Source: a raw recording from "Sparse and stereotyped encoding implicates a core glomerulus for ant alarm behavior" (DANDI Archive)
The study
The authors image odour-evoked calcium responses in the antennal lobe, the first smell centre of the brain, of living clonal raider ants (Ooceraea biroi). They ask how alarm pheromones are represented across its glomeruli, and how alike this is between individuals.

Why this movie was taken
It is one of many recordings in which ants receive an alarm pheromone, a general odorant or paraffin oil (negative control); it was not picked for what it shows. Here a worker 98-104 days into adulthood receives 0.75% 4-methyl-3-heptanone from 2.3 to 7.3 s. Olfactory sensory neurons express GCaMP6s (Orco-QF2 > QUAS-GCaMP6s), brighter when calcium rises. Two-photon imaging of the right lobe; up is lateral, right anterior, though the picture may be rotated or mirrored. Each frame is a maximum projection of 8 of 33 planes (35-140 µm deep), so depth is lost; 40 volumes, about 1.2 s apart, 0.385 µm per pixel. Left: fluorescence, dim planes brightened. Right: rise over the first two volumes, black 0% or less to white +150%; falls are not shown. Sideways shifts were cancelled, but not depth drift or bleaching; movement can give speckle, patches or bright edges.

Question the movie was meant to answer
Does fluorescence in the antennal lobe change around the odour pulse, and if so where, when and for how long?

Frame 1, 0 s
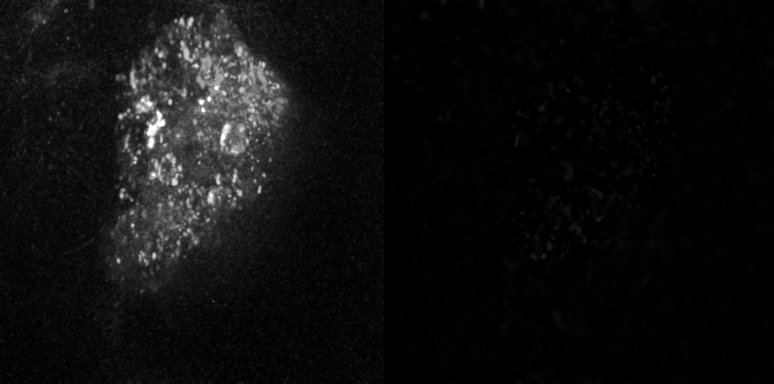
The right antennal lobe is at rest, before any odour arrives, and what glows is the incoming axons and terminals of olfactory sensory neurons, whose cell bodies sit out in the antenna. In insects generally, neurons sharing a receptor converge on the same glomerulus, where they synapse onto projection and local neurons; clonal raider ants have roughly 500 glomeruli. Odorant receptors work with the co-receptor Orco as cation channels, so an effective odour depolarises the neuron, spikes travel to the lobe, and calcium enters the terminals to drive transmitter release. GCaMP6s under Orco control therefore reports sensory input, not the lobe's output.

The experiment asks which glomeruli receive input when 4-methyl-3-heptanone, an alarm pheromone, arrives at 2.3 s.

Resting GCaMP6s fills a compact lobe, with granular neuropil, many bright puncta and a few brighter clumps or ring-like patches that may outline glomeruli. This unevenness probably combines sensor expression, terminal density and resting calcium, so brightness alone does not identify active glomeruli. The change map is almost dark, with only faint specks that form no glomerulus-shaped patch. Because this volume contributes to its own baseline, that darkness shows no distinct fluctuation but cannot exclude steady spontaneous firing.

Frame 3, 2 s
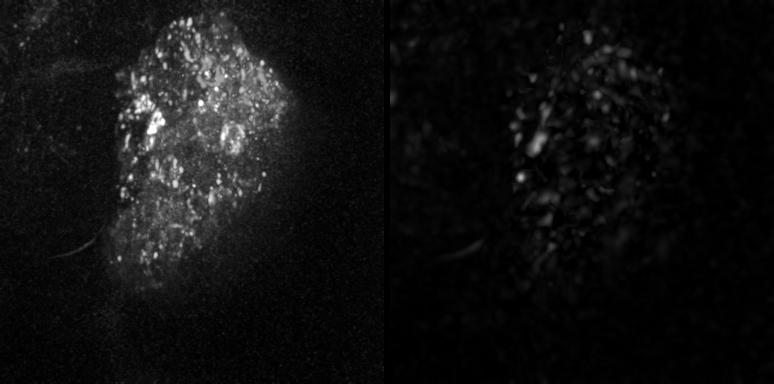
The lobe has probably moved slightly in depth just as the pheromone pulse is due, so this interval gives no clear sign of new sensory input. Small GCaMP6s rises appear almost everywhere, strongest beside the brightest clump at one edge, but most are scattered flecks rather than filled glomeruli. At the same time, several central puncta dim, the large ring-like patch changes from a crescent to a more even ring, and a thin curved strand outside the neuropil brightens. Different parts of terminals entering the imaged planes would explain all of these together, whereas calcium entry at terminals would not explain the strand.

The animal is alive, so muscle contraction or haemolymph pumping may have nudged the brain. This volume falls around valve opening, and odour must still reach the antenna and spikes the lobe. A very early response could hide in the elongated edge patch; persistence and growth there would support it.

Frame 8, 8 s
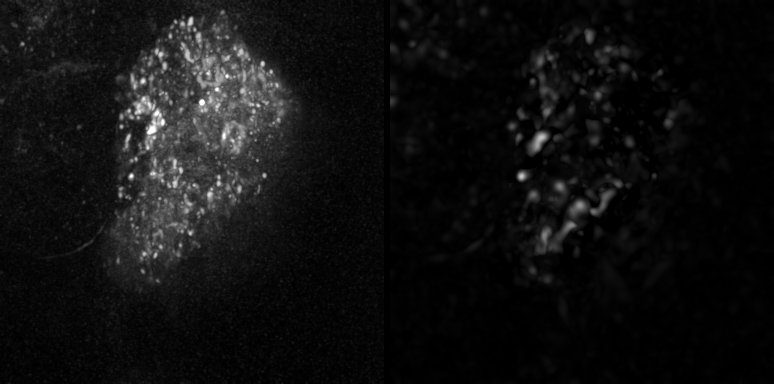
Sensory terminals in one small, glomerulus-shaped patch just lateral to the posterior bright clump probably take up calcium in response to 4-methyl-3-heptanone. The patch fills by 5 s, during the pulse, and holds a weak, fairly even rise of roughly 20-25% through 8 s. In a second trial of this ant with the same odour, a patch of the same shape lights up in the same place at the same time, but not in a trial with 4-methyl-3-hexanol; drift would hardly do that. One weakly driven glomerulus fits the sparse alarm-pheromone coding known in this species (PMC11265976).

Elsewhere depth drift is at least as likely. Curved rises along the medial-anterior margin appear by 5 s, hold at 6 s, then broaden at 7-8 s into a chain with rounder patches, strongest after the valve closes at 7.3 s. Delayed odour arrival could explain them, but the curved rises look like edges, the brightest clump and ring-like patch dim, specks outside the neuropil brighten and the outlying strand changes shape. The elongated edge patch fades mid-pulse and regains strength only at 7-8 s, as motion would also produce. A smooth decay of the rounder patches would favour sensory input; further shape change would favour drift.

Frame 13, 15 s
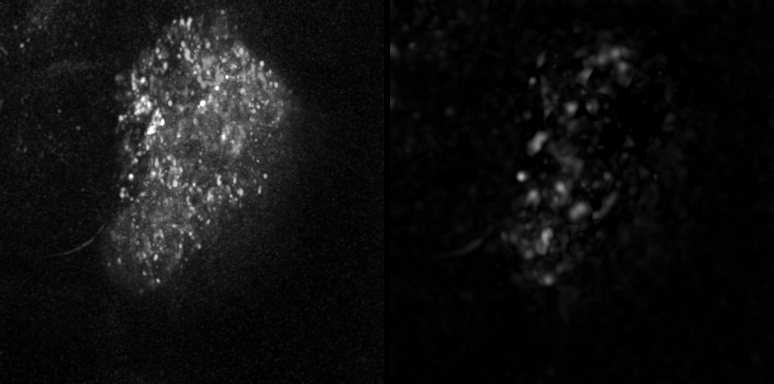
The glomerulus-shaped patch lateral to the posterior clump loses signal slowly after the pulse, as clearing odour and falling terminal calcium would produce, although the lobe is still shifting in depth. Its rise, near 25% at 10 s, dips at 11 s, recovers at 12 s and falls to about 15% by 13-15 s, keeping much of its outline. In the second trial of this ant with the same odour, the matching patch also fades over many seconds, which supports a weak sensory response.

The rest of the lobe behaves more like moving tissue. The rounder patch at the medial-anterior margin and the elongated edge patch stay raised at 10 s and drop together at 11 s as the strand outside the neuropil brightens. The rounder patch has largely recovered by 12 s, the elongated one only partly by 15 s. A shared, reversible dip with an opposite change in a non-glomerular structure fits tissue leaving the imaged planes and partly returning.

Rises also fill the medial end, strongest at 11-13 s, where the fluorescence of one spot stands about half above its start, while the ring-like patch loses its outline. In the second trial these medial patches only flicker on and off, so calcium there is possible but poorly supported.

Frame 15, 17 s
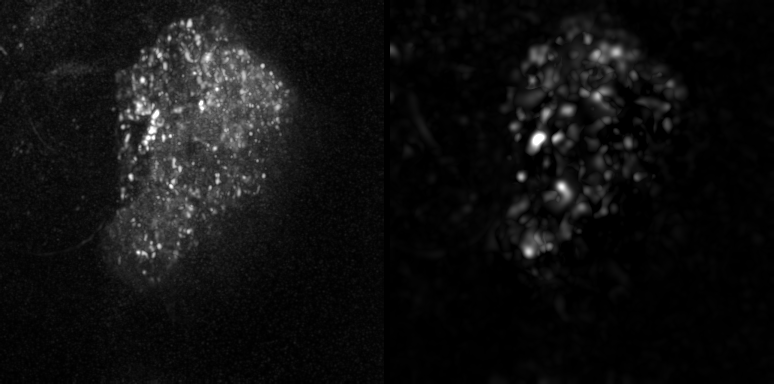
The antennal lobe jolts abruptly in depth at 17 s, probably because the living ant moved, rather than receiving a new wave of sensory input. Little changes at 16 s. Then, within one volume, fine mottled rises fill most of the lobe, about 10 s after the valve closed.

GCaMP6s fluorescence shows no matching overall brightening. Instead, many central puncta disappear, the bright posterior clump resolves into a string of beads, the ring-like patch is nearly lost, and the strand outside the neuropil fades while another thin line appears nearby. Calcium entry cannot swap non-glomerular structures in and out like this. Contraction of head or gut muscles is a plausible cause, but not one visible here.

The elongated edge patch weakens at 16 s and reaches its strongest rise with the jolt, so its persistence no longer supports odour input. The rounder patch at the medial-anterior margin shrinks as its curved neighbour brightens, weakening its case too. A late burst in some terminals could still be hidden.

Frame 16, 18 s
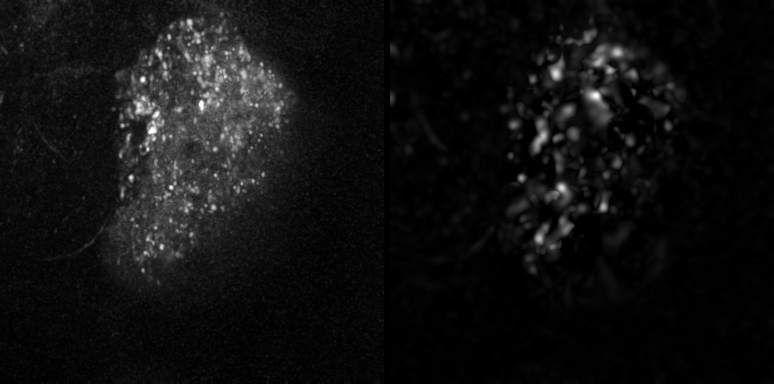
The lobe has not settled back after its jolt. It is probably still moving or deforming, with no sign of a coordinated wave of sensory input. The elongated edge patch drops from saturation and becomes a thin, wavy strip within one volume, while a patch in the lateral half strengthens and spreads into a comet shape. Sensory terminals losing or gaining calcium could explain either change alone, and GCaMP6s can dim partly in 1.2 s. But the beads of the posterior clump also regroup, and the thin line beside the medial end sharpens outside the neuropil, so different tissue is probably entering the imaged planes.

A hook-shaped rise in the medial half keeps its place and form from 17 s, as do several small spots. That persistence could mean sustained calcium in a few terminals, but a lasting displacement from the baseline position would do the same. Nearly 11 s after the valve closed, neither is good evidence of a pheromone response.

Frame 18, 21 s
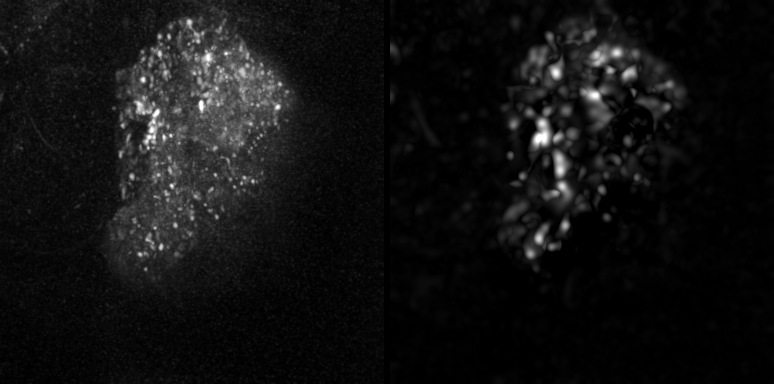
The lobe now seems to be drifting slowly around a displaced position rather than jolting, and its sensory terminals still show no coordinated wave of input. The comet-shaped patch, the hook and many small spots keep their places over these three volumes, as expected if the tissue has nearly settled away from its baseline depth. Sustained calcium in those terminals is possible but less likely, since they rose with the jolt.

The elongated patch beside the posterior clump is saturated again by 19 s and stays so at 21 s, while a second patch just medial to it grows. Renewed sensory firing could do this, but the neighbouring beads of the clump also regroup, and a small shift of such bright structures produces large apparent rises. Meanwhile a patch near the medial-anterior edge vanishes by 19 s, the thin line beside the medial end fades, and a rounded, granular area stands out more clearly in the anterior half. These exchanges favour slow drift. Nearly 14 s after the valve closed, they add no good evidence for a pheromone response.

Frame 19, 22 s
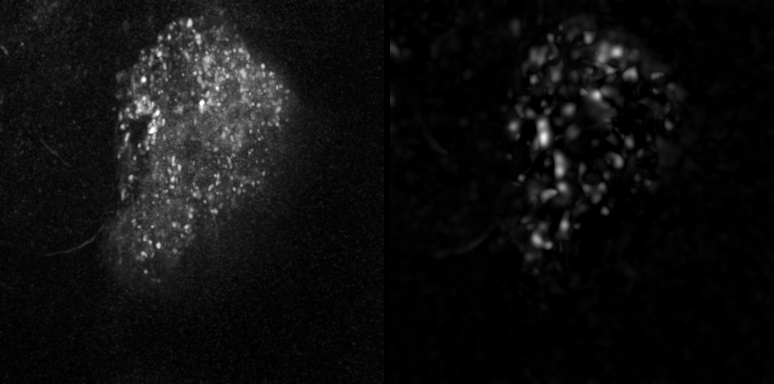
The lobe has probably shifted in depth again within one volume, so the slow drift inferred at 21 s was not a settled position. Rises weaken across much of the sensory neuropil: the elongated patch beside the posterior clump narrows and drops from saturation, the comet-shaped patch loses most of its tail, and the hook separates into two pieces.

Falling calcium in many terminals could dim GCaMP6s like this. But a curved strand appears outside the neuropil, running to the posterior-medial edge, as the fainter line farther lateral changes position. The clump's beads also regroup, and the rounded anterior area loses its outline. Tissue sliding through the imaged planes explains all of these together, perhaps partly back toward its baseline depth.

The second elongated patch and several small spots keep their places, while a small crescent in the anterior half strengthens slightly. Almost 15 s after the valve closed, such isolated spots are poor evidence for pheromone-driven input.

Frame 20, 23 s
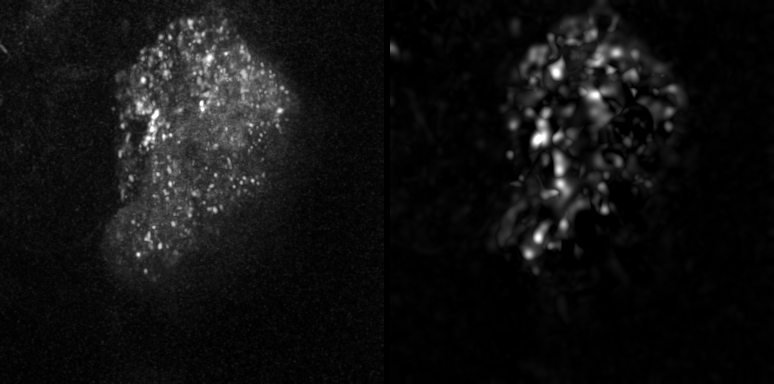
The lobe has probably moved again in depth, partly reversing the shift at 22 s, so its sensory terminals still show no clear new input. The elongated patch beside the posterior clump saturates again in a different shape, the comet-shaped patch regains its tail, and a compact spot near the lateral end brightens sharply. Renewed calcium entry could explain such isolated rises, but the curved strand outside the neuropil vanishes in the same volume and the clump's beads draw into a tighter streak, which calcium cannot do.

The medial end also takes on a smoother, rounded outline, with new curved rises along its posterior side. In the anterior half, a round area free of rises gains a sharp border, and another opens at the medial-anterior margin; falls are hidden, so neither shows inhibition. Displaced tissue boundaries fit better.

This back-and-forth suggests repeated movement, perhaps muscular, rather than pheromone-driven activity nearly 16 s after valve closure.

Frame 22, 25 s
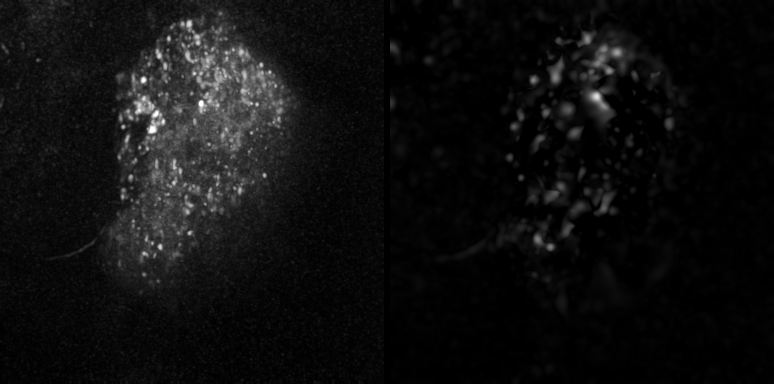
The lobe has probably moved again in depth, abruptly between 24 and 25 s, so the widespread loss of signal is unlikely to mean that many sensory terminals fell silent together. Almost nothing changes at 24 s. One volume later, rises collapse through most of the neuropil: both elongated patches near the posterior clump nearly disappear, and so does the anterior crescent.

Calcium clearance could dim GCaMP6s partly in that time, but the curved strand running to the posterior-medial edge, only faintly visible at 24 s, reappears clearly as at 22 s. The clump's streak also gathers into a rounder group of beads, and the medial end loses its smooth outline. The tissue has probably returned partway toward its baseline depth, though the strand still registers as a rise, so the match is incomplete.

The comet-shaped patch dims but keeps its head and tail. Sustained calcium there is possible; however, it emerged after the 17 s jolt, and nearly 18 s after valve closure it remains weak evidence of a pheromone response.

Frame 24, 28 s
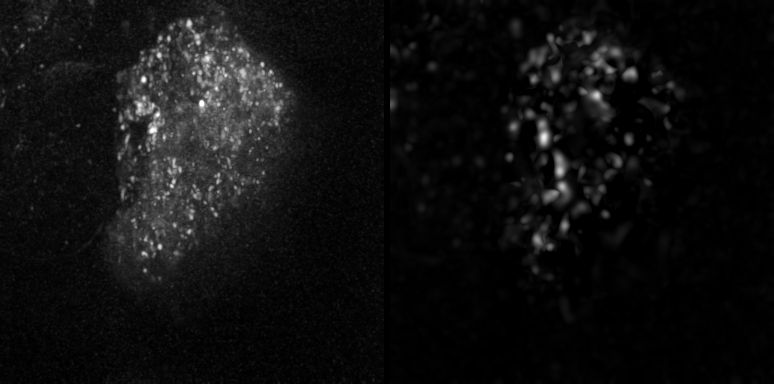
The lobe has probably shifted in depth again, mainly between 27 and 28 s, so its sensory terminals still show no clear new input. The partial return toward baseline depth inferred at 25 s lasted only about one more volume. Little but gradual dimming occurs by 27 s. Then a chain of elongated rises appears along the posterior side, beside and medial to the bright clump, roughly where the two elongated patches stood before 25 s, and small spots multiply laterally.

Renewed calcium entry could brighten such terminals. But in the same volume the curved strand at the posterior-medial edge almost vanishes, a faint line appears outside the neuropil farther lateral, and the clump's beads spread into an arch beside a wider dark gap. This again links the posterior rises to displacement.

The comet-shaped patch stays in place, dimming at 27 s and strengthening again at 28 s along with its neighbours. That shared swing suits tissue movement better than slow calcium clearance, and almost 21 s after valve closure the patch cannot be tied to the pheromone.

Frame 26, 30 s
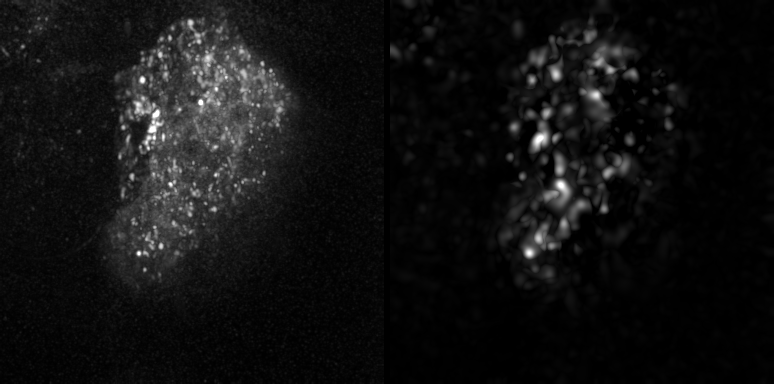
The medial part of the lobe has probably kept shifting or deforming, so its sensory terminals still show no clear new input. Rises strengthen gradually rather than in one jump: the chain beside and medial to the posterior clump persists, its hooked part brightens, and new spots build at the medial end at 29 s and intensify by 30 s.

Calcium entering a few terminals could produce such local growth. But the medial puncta also rearrange, the clump's beads draw into a bright column beside the dark gap, and the neighbouring elongated rise tilts as it brightens. The curved strand at the posterior-medial edge sharpens at 29 s and weakens again at 30 s, while the line farther lateral fades.

This time the strand returned without the rises collapsing, so it is a poorer guide to baseline depth than I suggested at 25 s; uneven deformation may fit better. The comet-shaped patch strengthens at 29 s with its neighbours and mostly holds at 30 s, though its tail weakens. Nearly 23 s after valve closure, nothing here points to the pheromone.

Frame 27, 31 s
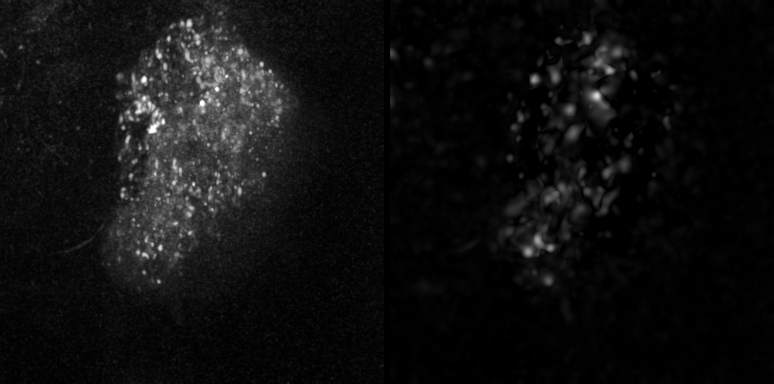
The lobe has probably shifted in depth again within one volume, so the loss of signal is unlikely to mean that its sensory terminals fell silent together. The chain of rises beside and medial to the posterior clump collapses, its hooked part breaks into faint pieces, and many small lateral spots dim.

Falling calcium could contribute, since GCaMP6s can dim partly in 1.2 s. But the curved strand outside the neuropil reappears sharply at the posterior-medial edge, and the clump's bright column regroups into a rounder cluster, much as at 25 s. The strand has thus again returned with a collapse of rises, so I discounted it too far at 30 s: it seems to mark a recurring tissue position, if not exactly baseline.

The comet-shaped patch keeps its head and tail while its neighbours fade. Sustained calcium there remains possible, but its appearance after the 17 s jolt and the nearly 24 s since valve closure leave no clear link to the pheromone.

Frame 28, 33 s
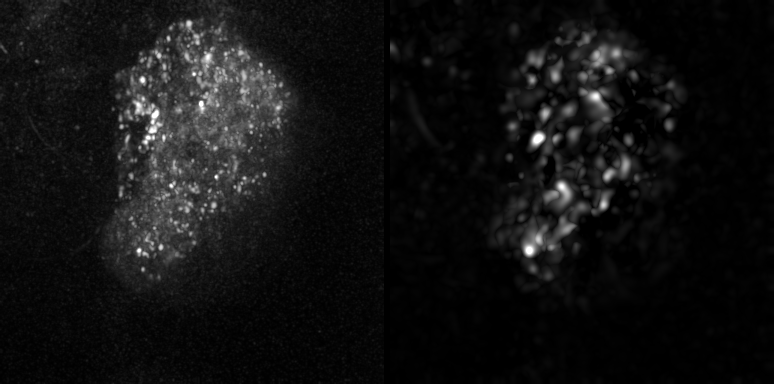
The lobe has probably swung back toward the displaced position it held around 28-30 s, so the returning rises are unlikely to be a fresh burst of sensory input. Within one volume, the hook in the medial half re-forms, an elongated patch beside the posterior clump and a spot at the medial end saturate, and mottled rises spread through the neuropil. Renewed calcium entry could brighten these terminals, but the curved strand at the posterior-medial edge almost vanishes as the line farther lateral reappears outside the neuropil, and the clump's beads draw into a column beside the dark gap again.

The same tissue arrangements keep recurring, which suggests repeated movement between similar positions, perhaps muscular. At one volume per 1.2 s, its true rhythm could be missed.

The comet-shaped patch keeps its form but brightens with the rest, its tail most clearly, so it too may follow tissue position rather than sustained calcium. Nearly 26 s after valve closure, nothing links it to the pheromone.

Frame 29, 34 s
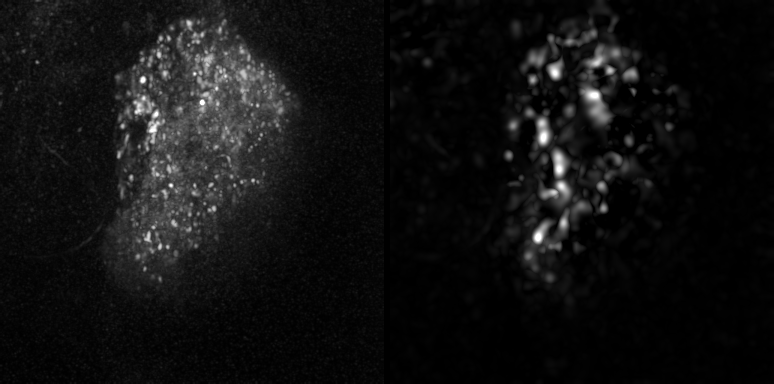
The lobe has probably moved or deformed again, because rises grow in some places and vanish in others with no coordinated wave of sensory input. Beside and medial to the posterior clump, two elongated patches become prominent and extend the chain toward the hook, while the saturated spot at the medial end is lost and mottled rises fade across much of the anterior half. Calcium entering some terminals and clearing from others could produce this mixture. But the clump's bead column also loosens into a blurred cluster, and the curved strand reappears outside the neuropil at the posterior-medial edge.

This time the strand returns as the posterior chain strengthens, so the recurring positions I proposed at 31 and 33 s are too simple; uneven deformation fits better.

The comet-shaped patch brightens and its tail broadens while neighbours dim. A local calcium rise is possible there, but nearly 27 s after valve closure, one volume amid movement cannot tie it to the pheromone.

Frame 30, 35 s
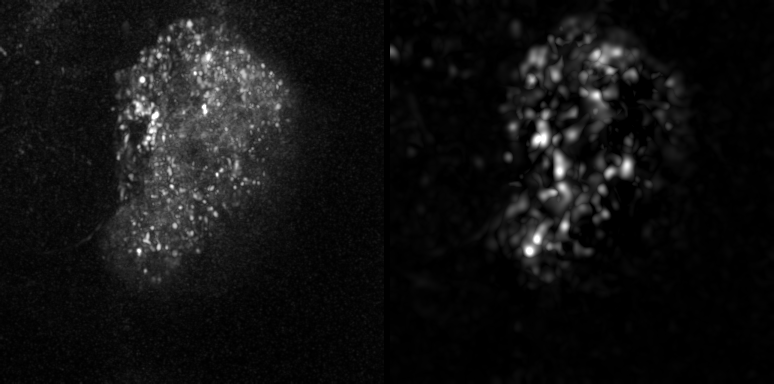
The lobe has probably shifted in depth or deformed again, so its sensory terminals show a reshuffled pattern rather than a coordinated new input. Mottled rises spread back through the neuropil, the spot at the medial end saturates as it did at 33 s, and a compact patch brightens in the anterior half, while the hook and the elongated patches beside it mostly keep their places. Calcium entry could explain the compact patch alone. But the clump's beads gather into a column beside the dark gap again, the curved strand at the posterior-medial edge weakens, and the line farther lateral fades from view outside the neuropil.

The comet-shaped patch loses most of its broad tail, so its brightening at 34 s lasted one volume. GCaMP6s decay could contribute, but a bright punctum at the same place is replaced by a pair slightly more medial, weakening the case for sustained calcium that I kept open. Almost 28 s after valve closure, nothing points to the pheromone.

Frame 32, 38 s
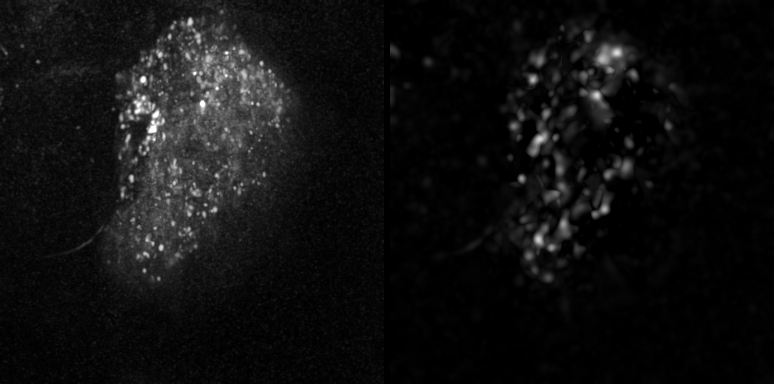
The lobe has probably shifted in depth or deformed in two steps, by 36 s and again by 38 s, so its sensory terminals are unlikely to have fallen silent together. At 36 s the elongated patch beside the posterior clump strengthens and saturates more fully while the next patch medial to it dims, and the curved strand outside the neuropil begins to return. One volume later, rises weaken through much of the neuropil: that elongated patch dims, the bright spot at the medial end nearly disappears, and the compact anterior patch loses most of its signal.

GCaMP6s decay could contribute, but the strand sharpens at the posterior-medial edge as the clump's bead column regroups into a hooked cluster. This pairing of a clear strand with collapsing rises recurs from 25 and 31 s, though 34 s broke it, so it suggests a frequent tissue position rather than a fixed one.

The comet-shaped patch dims but keeps its head and tail, and a patch near the lateral end broadens while neighbours fade. Local calcium is possible in both, but about 30 s after valve closure neither can be tied to the pheromone.

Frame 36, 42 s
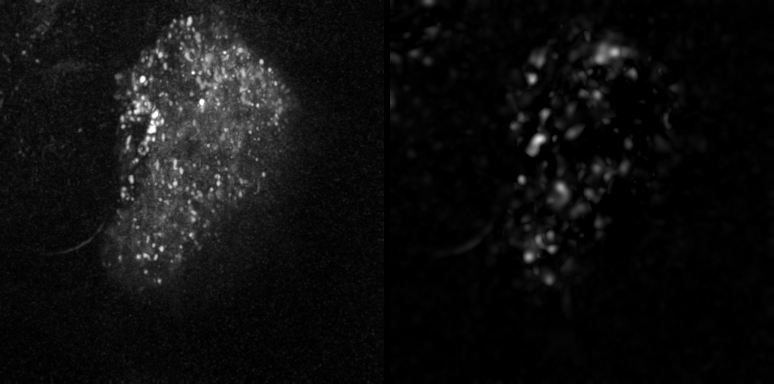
The lobe has probably kept moving or deforming between 38 and 42 s, so its sensory terminals still show no sustained or coordinated input. Rises alternate from volume to volume: they hold or strengthen slightly at 39 s, weaken at 40 s, strengthen at 41 s when the elongated patch beside the posterior clump saturates and the hook fills out, then fade through most of the neuropil at 42 s. The curved strand outside the neuropil runs opposite, fainter at 39 and 41 s and clearer at 40 and 42 s. Alternating calcium in terminals would not explain that strand; rhythmic muscle contraction or haemolymph pumping might, although sampling every 1.2 s could disguise the true period.

The comet-shaped patch, steady until 40 s, thins at 41 s as neighbours brighten and has lost nearly all its tail by 42 s, leaving a small spot. Calcium clearance is possible, but a faint structure also appears outside the lobe beyond its lateral end at 42 s, which suggests further displacement. Almost 35 s after valve closure, this loss says little about the pheromone.

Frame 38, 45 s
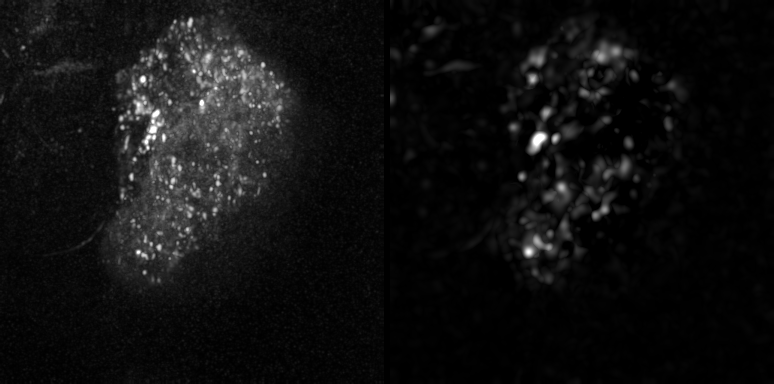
The lobe has probably moved or deformed again, carrying different sensory terminals into the imaged planes rather than receiving coordinated new input. Rises return over two volumes: by 44 s elongated patches form along the anterior margin of the medial half and the medial end brightens, then at 45 s the patch beside the posterior clump saturates as a small spot next to it strengthens.

Renewed calcium entry could brighten that pair, which grows in place. But the clump's beads draw into a column as a small ring beside them disappears, the strand outside the neuropil fades, and a spindle-shaped structure outside the lobe, posterior to its lateral end, sharpens from 44 s. The anterior-margin patches also break into shorter pieces within one volume.

The comet-shaped patch, reduced to a small spot at 42 s, regains its head and a faint tail at 44 s and loses both at 45 s. Such switching in place suits tissue entering and leaving the planes better than calcium clearance.

Rises strengthen in both volumes while the strand stays clear at 44 s, so the alternation at 39-42 s did not continue, weakening my suggestion of rhythmic movement. Almost 38 s after valve closure, nothing here points to the pheromone.

